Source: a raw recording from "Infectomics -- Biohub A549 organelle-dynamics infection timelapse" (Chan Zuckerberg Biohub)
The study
The archive collects 3D timelapses of live A549 human lung adenocarcinoma cells carrying fluorescent organelle reporters, uninfected or infected with Zika or dengue virus, filmed on the Mantis label-free and light-sheet microscope.

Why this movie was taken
It is one field (well C4) of 12 filmed with this marker after dengue infection at MOI 5; 12 uninfected fields are the control. It was not chosen for what it shows and may be uneventful. Top panel: fluorescence, green = SEC61B (endoplasmic reticulum), magenta = mCherry viral infection sensor. From general knowledge, not the record, such sensors are anchored in the ER and can enter the nucleus once cut by the viral protease. Bottom panel: label-free phase of the same field, one plane. 50 frames, 26.6 min apart, from 3.5 to 25.24 h after infection (taking the archive's 'hours post perturbation' as the first frame); virus was added before filming. 0.182 µm per pixel. Frames 33 and 40 are empty (black). Fluorescence is a projection that may not span the whole cell depth, shown at gamma 0.7 with fixed contrast; the brightest parts can saturate. Bleaching, drift and focus are uncorrected.

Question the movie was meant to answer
Do the ER marker, the sensor's location and brightness, and the cells' shape and number change over this period, and if so when and in which cells?

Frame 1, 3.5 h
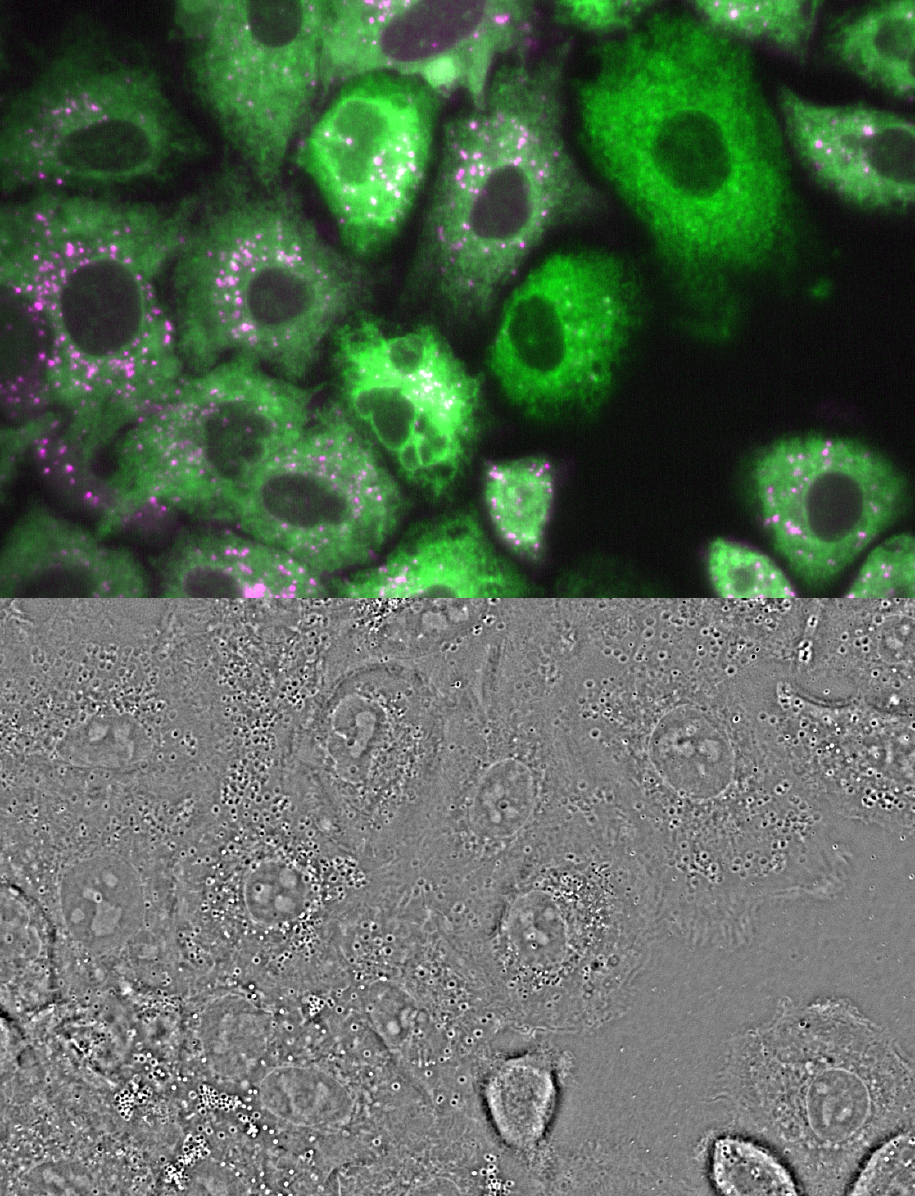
These A549 cells, a lung adenocarcinoma line, form a spread epithelial sheet with an open edge, and each depends on its ER to make, fold and ship membrane and secreted proteins. SEC61B belongs to the translocon through which new proteins enter the ER, so it marks the reticulum and the nuclear envelope continuous with it. Dengue is known to use this same membrane: its polyprotein is made and cut there, and its RNA replicates in pockets of remodelled ER. The sensor should report the viral protease, probably by releasing mCherry into the nucleus once cut.

At 3.5 h most cells look intact, with fine ER spreading outward from oval nuclei, clear nucleoli in phase and many refractile granules, probably lipid droplets or other vesicles. Most nuclei hold little mCherry, giving no clear sign of widespread cleavage; one at the upper edge looks somewhat brighter, but overlying signal could explain that. Much of the sensor sits in perinuclear puncta, perhaps lysosomes or aggregates, rather than smooth ER. Reporter levels vary, and two SEC61B-rich cells show almost no sensor, so they could be infected unseen. One central cell already has dense ER around several rounded, SEC61B-rimmed compartments, either nuclear lobes or vacuoles; one frame cannot tie this to virus. A few compact, phase-bright cells are poorly spread.

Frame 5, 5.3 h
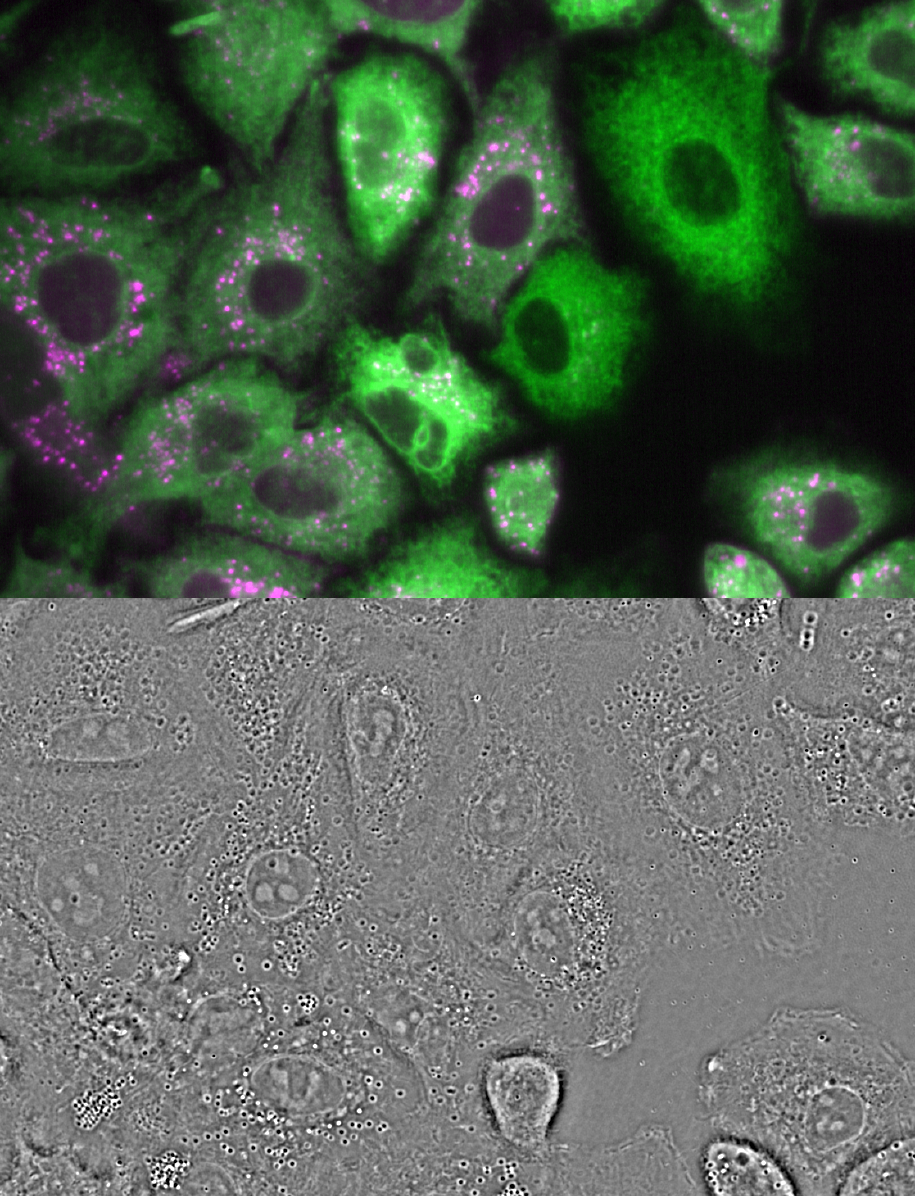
Dengue protease activity is not yet clearly reported. Nuclear mCherry is flat in the paired cell nearer the large left one, in the elongated cell above the centre and in the cell beside the large left one; it edges up by only about a fifth to a third in the large left cell, the lower of the paired cells and the isolated cell beyond the gap. Much of the new nuclear tint appears because the SEC61B haze over the nuclei fades, by roughly half in the elongated cell. So small a change cannot be separated from depth and overlap, and a published ER-anchored dengue sensor first moved to the nucleus at about 8 h (PMC9640912). Puncta hold most of the sensor; uninfected fields filmed alongside carry the same puncta, so they are not a sign of infection.

The central cell remodels its SEC61B-rimmed compartments quickly: the cluster of small ones gives way by 3.9 h to fewer, larger ones, with a small ring persisting among them. Phase shows nucleoli inside the largest compartment, so at least part of this is nucleus, and the shifting partitions may be folds of nuclear envelope, though swollen ER beside it and shifting depth remain possible. Elsewhere the ER keeps its fine texture. Cells bordering the gap extend and ruffle thin lamellae, so they remain motile, and no division or death is evident.

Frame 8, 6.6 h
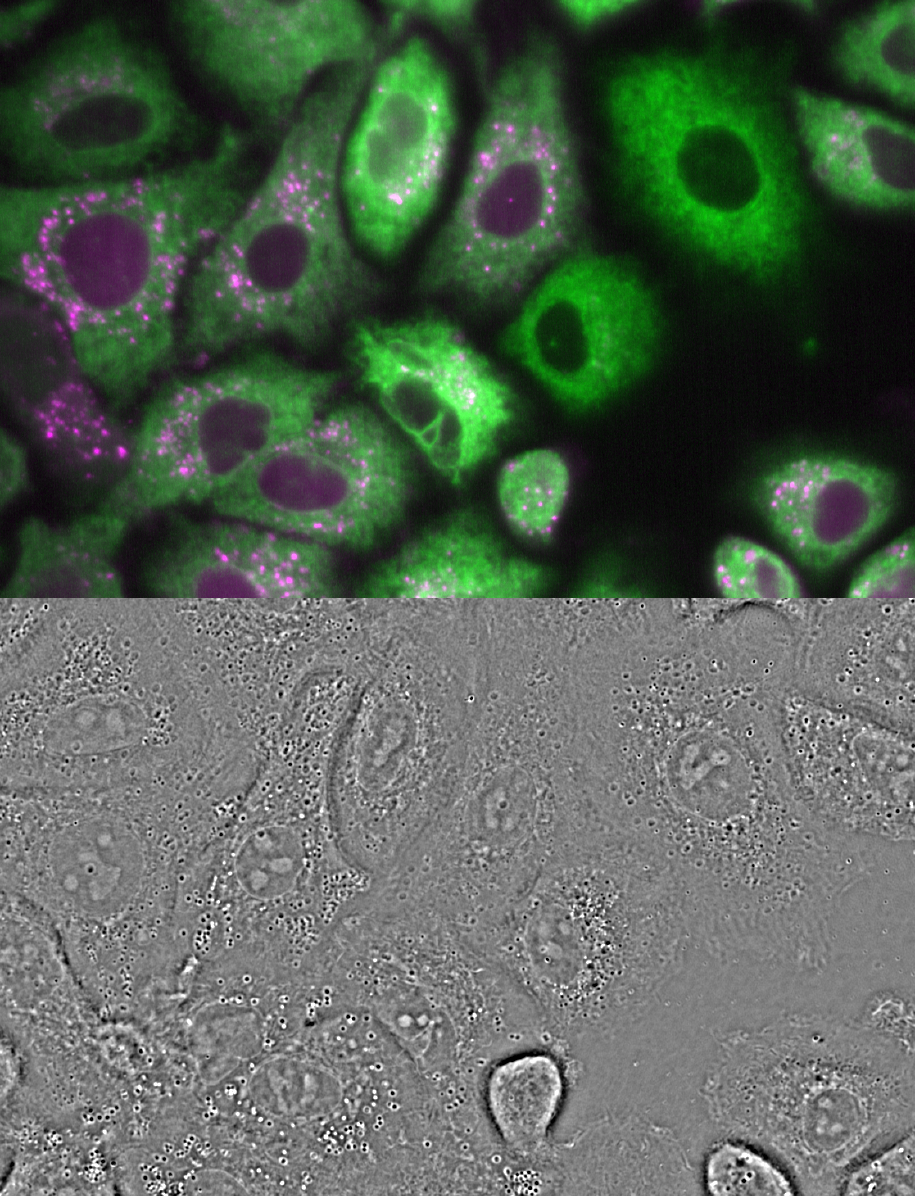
Nuclear mCherry now rises in most sensor-positive cells: it nearly doubles since 5.3 h in the large cell at the left and gains about 40% in the lower of the paired cells and in the isolated cell beyond the gap, while the nuclei of the two SEC61B-rich, sensor-poor cells stay dark. Nuclei of sensor-bearing cells in uninfected fields filmed alongside show no such build-up, so neither slow leakage nor a drifting focus explains it, and gradual release of cleaved sensor is the best reading. At MOI 5 many cells could respond within a few hours of one another. Puncta remain abundant, so they are not visibly emptying.

In the central cell the upper compartment fades by 6.2 h and the small ring flattens into a forked SEC61B partition. Phase shows nucleoli within this dark region and the partition running beside them, which supports folds of nuclear envelope.

Cells still migrate, and the sheet withdraws a lamella from the gap by 5.7 h. I see no division or death.

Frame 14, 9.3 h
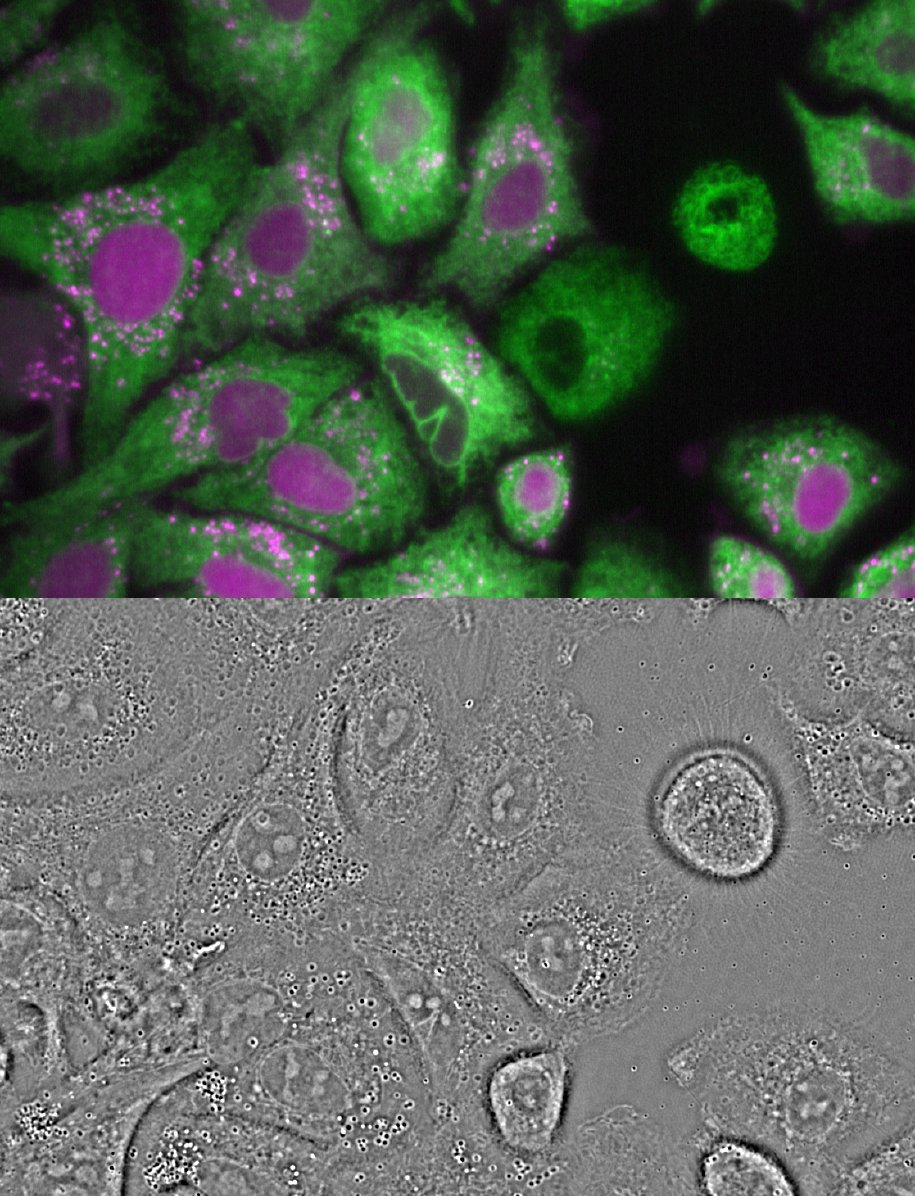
Nuclear mCherry now rises strongly, most in the large left cell, the lower of the paired cells and the isolated cell beyond the gap, where it is about four to five times its 3.5 h level. Progressive accumulation, unequal between neighbours and absent from uninfected fields filmed alongside, makes cleavage by the viral protease the best explanation. The central cell carries puncta yet its nucleus gains barely any mCherry, so having sensor is not enough; its infection probably lags. Puncta persist, as they do in uninfected cells, and may not be the cleavable pool.

The larger SEC61B-rich, sensor-poor cell, flat until 8.8 h, rounds up by 9.3 h. Thin retraction fibres and ER ringing a cleared centre, without visible nucleoli, suggest mitotic entry, though division has not yet occurred and early death is possible.

The small compact cell blebs from 7.5 h, calms at 8.4 h and is smooth by 8.8 h. Its mCherry-filled nucleus appears abruptly as blebbing begins, perhaps partly because the cell reorients.

The central cell's forked SEC61B partitions persist within its nucleolus-bearing compartment, favouring nuclear-envelope folds.

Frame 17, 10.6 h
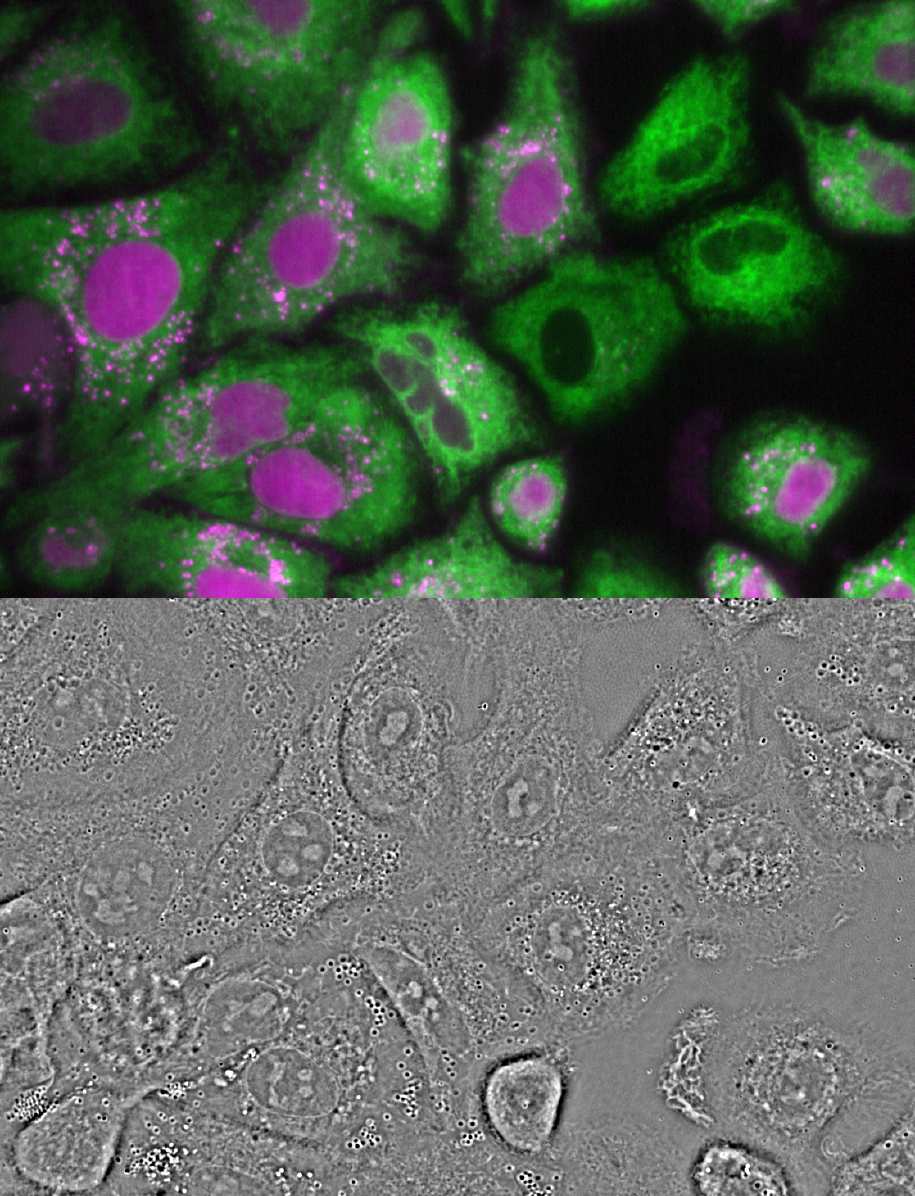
The rounded, SEC61B-rich cell was in mitosis, not dying: by 9.7 h it has become two daughters, which flatten and spread into the gap by 10.6 h, each regaining fine peripheral ER and a SEC61B-lined nuclear region. Division within one 27-min interval shows that a cell in this dengue-exposed field can still complete the cycle; with almost no sensor, its infection status stays unknown. SEC61B partitions cross both daughters' nuclear regions, probably folds in re-forming envelopes. The central cell's similar partitions regroup into several oval compartments, so they need not be viral.

At the lower left, a sensor-positive cell also opens its nucleus, most likely in mitosis. Its filled mCherry nucleus at 9.3 h empties into the whole cytoplasm at 9.7 h, as expected when the envelope breaks down; the cell is a smooth sphere at 10.2 h and collects mCherry again around a small re-forming nucleus by 10.6 h. The cell sits at the field edge, so a sister could lie out of view. Nuclear sensor signal, and so probably infection, had not stopped it from entering division.

Nuclear mCherry keeps climbing in the elongated cell and in the cell beside the large left one, which were dimmer at 9.3 h. The large cell brightens more slowly. Responses are therefore staggered, as expected if protease activity starts at different times, while the central nucleus stays nearly dark.

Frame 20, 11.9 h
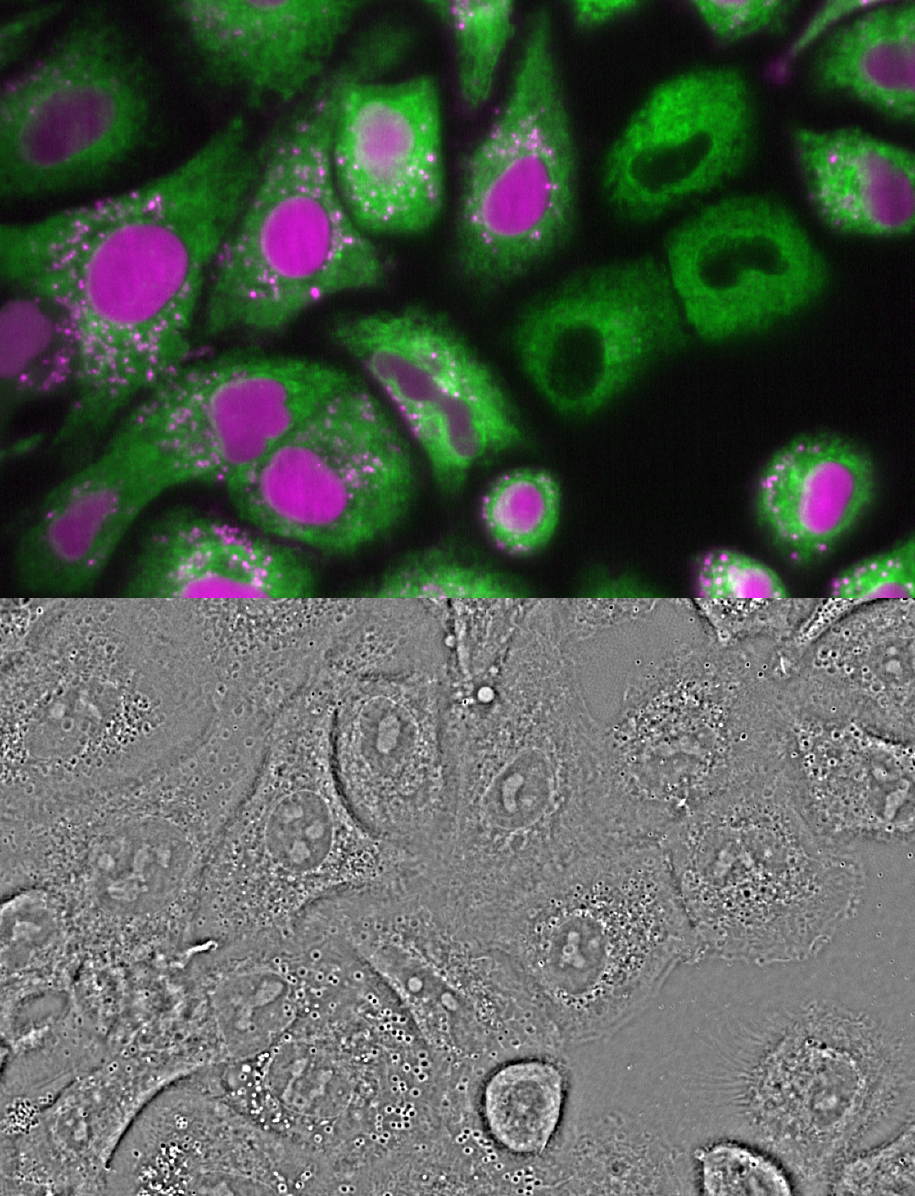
Nuclear mCherry rises again in most sensor-positive cells, by more than half in the cell beside the large left one since 10.6 h and by about a quarter in the elongated cell, while the SEC61B-rich, sensor-poor nuclei stay dark. This fits continuing release of cleaved sensor. Peripheral ER blurs in nearly every cell at 11.5 h, but nuclear mCherry is as high or higher at 11.9 h when the ER is sharp again, so the shift in focus does not explain the rise.

The central cell's nucleus now has a clear mCherry tint, about twice its 9.3 h level, a late but real response. Its separate compartments give way to two connected lobes, each with a rounded nucleolus in phase, which strengthens the view that they are one deeply folded nucleus.

In the daughters, the SEC61B partitions clear to leave single curved nuclei, as expected while envelopes re-form and nuclei expand, though focus may contribute. The right-hand daughter now meets its neighbour along a straight border.

The lower-left cell that had rounded respreads with one smooth mCherry nucleus, clearly smaller than before rounding, and its nucleoli return. This fits a daughter re-importing cleaved sensor after mitosis, with its sister probably beyond the field edge, though completed division was not seen.

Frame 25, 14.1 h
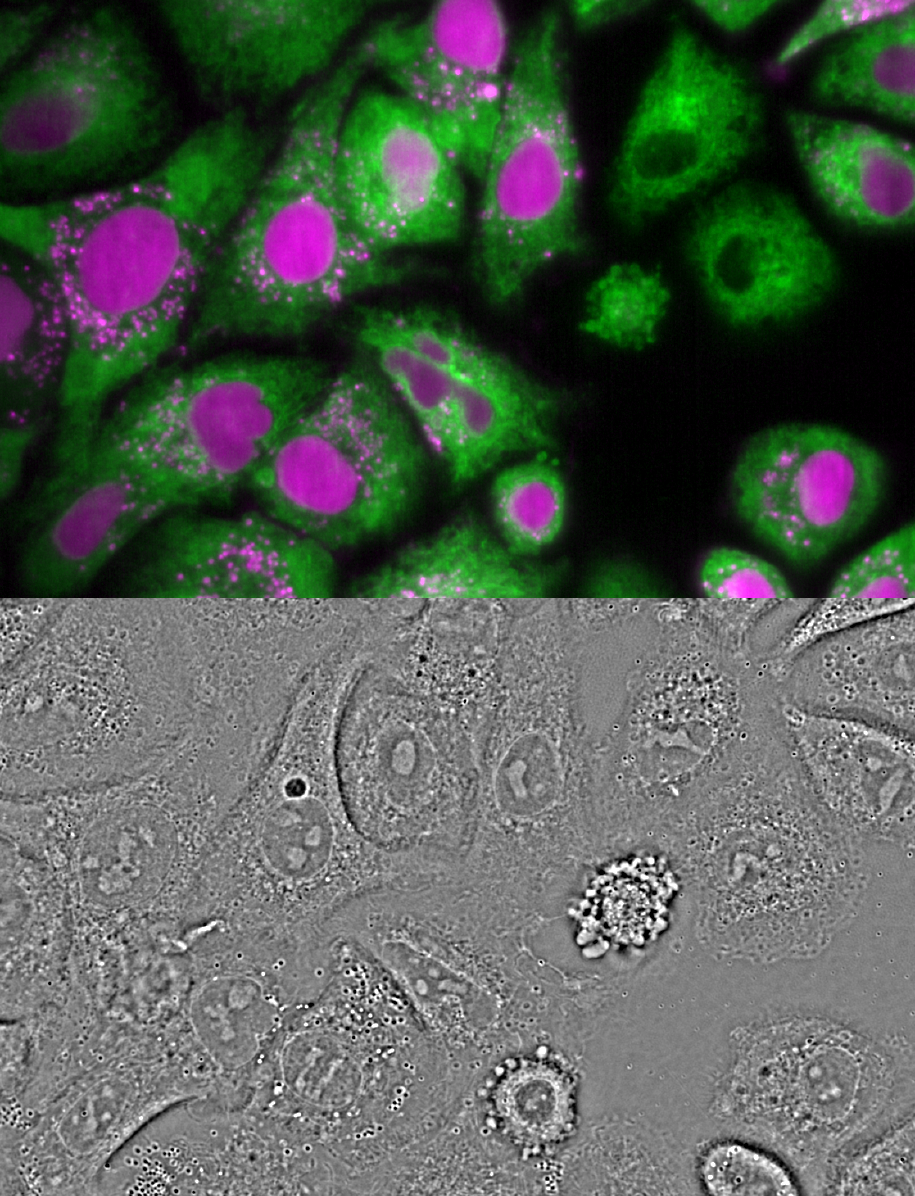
A SEC61B-rich, sensor-poor cell collapses and is probably dying by apoptosis. This is the neighbour that bordered the right-hand daughter, apparently the one that had not divided. It is still spread with an oval nucleus at 13.3 h, then contracts against the daughter by 13.7 h. By 14.1 h it is a detached, densely blebbed ball with no visible nuclear clearing, unlike the smoother mitotic rounding seen earlier. Actomyosin contraction probably pulls it off its adhesions. Without sensor, its own infection cannot be read, but no comparable collapse occurs in three uninfected fields filmed alongside.

Both daughters survive with dark nuclei. The compact cell blebs again from 13.3 h and has not recovered by 14.1 h. Its nucleus keeps mCherry, and because it survived an earlier episode, death is not certain.

The central nucleus regroups into several lobes that share a mCherry tint, supporting one folded or multilobed nucleus. Sensor nuclei now diverge without reaching the display limit: the elongated cell and the cell beside the large left one still climb, whereas the large left cell has passed its peak and slips slightly. A strongly mCherry-positive cell migrates in from the upper edge.

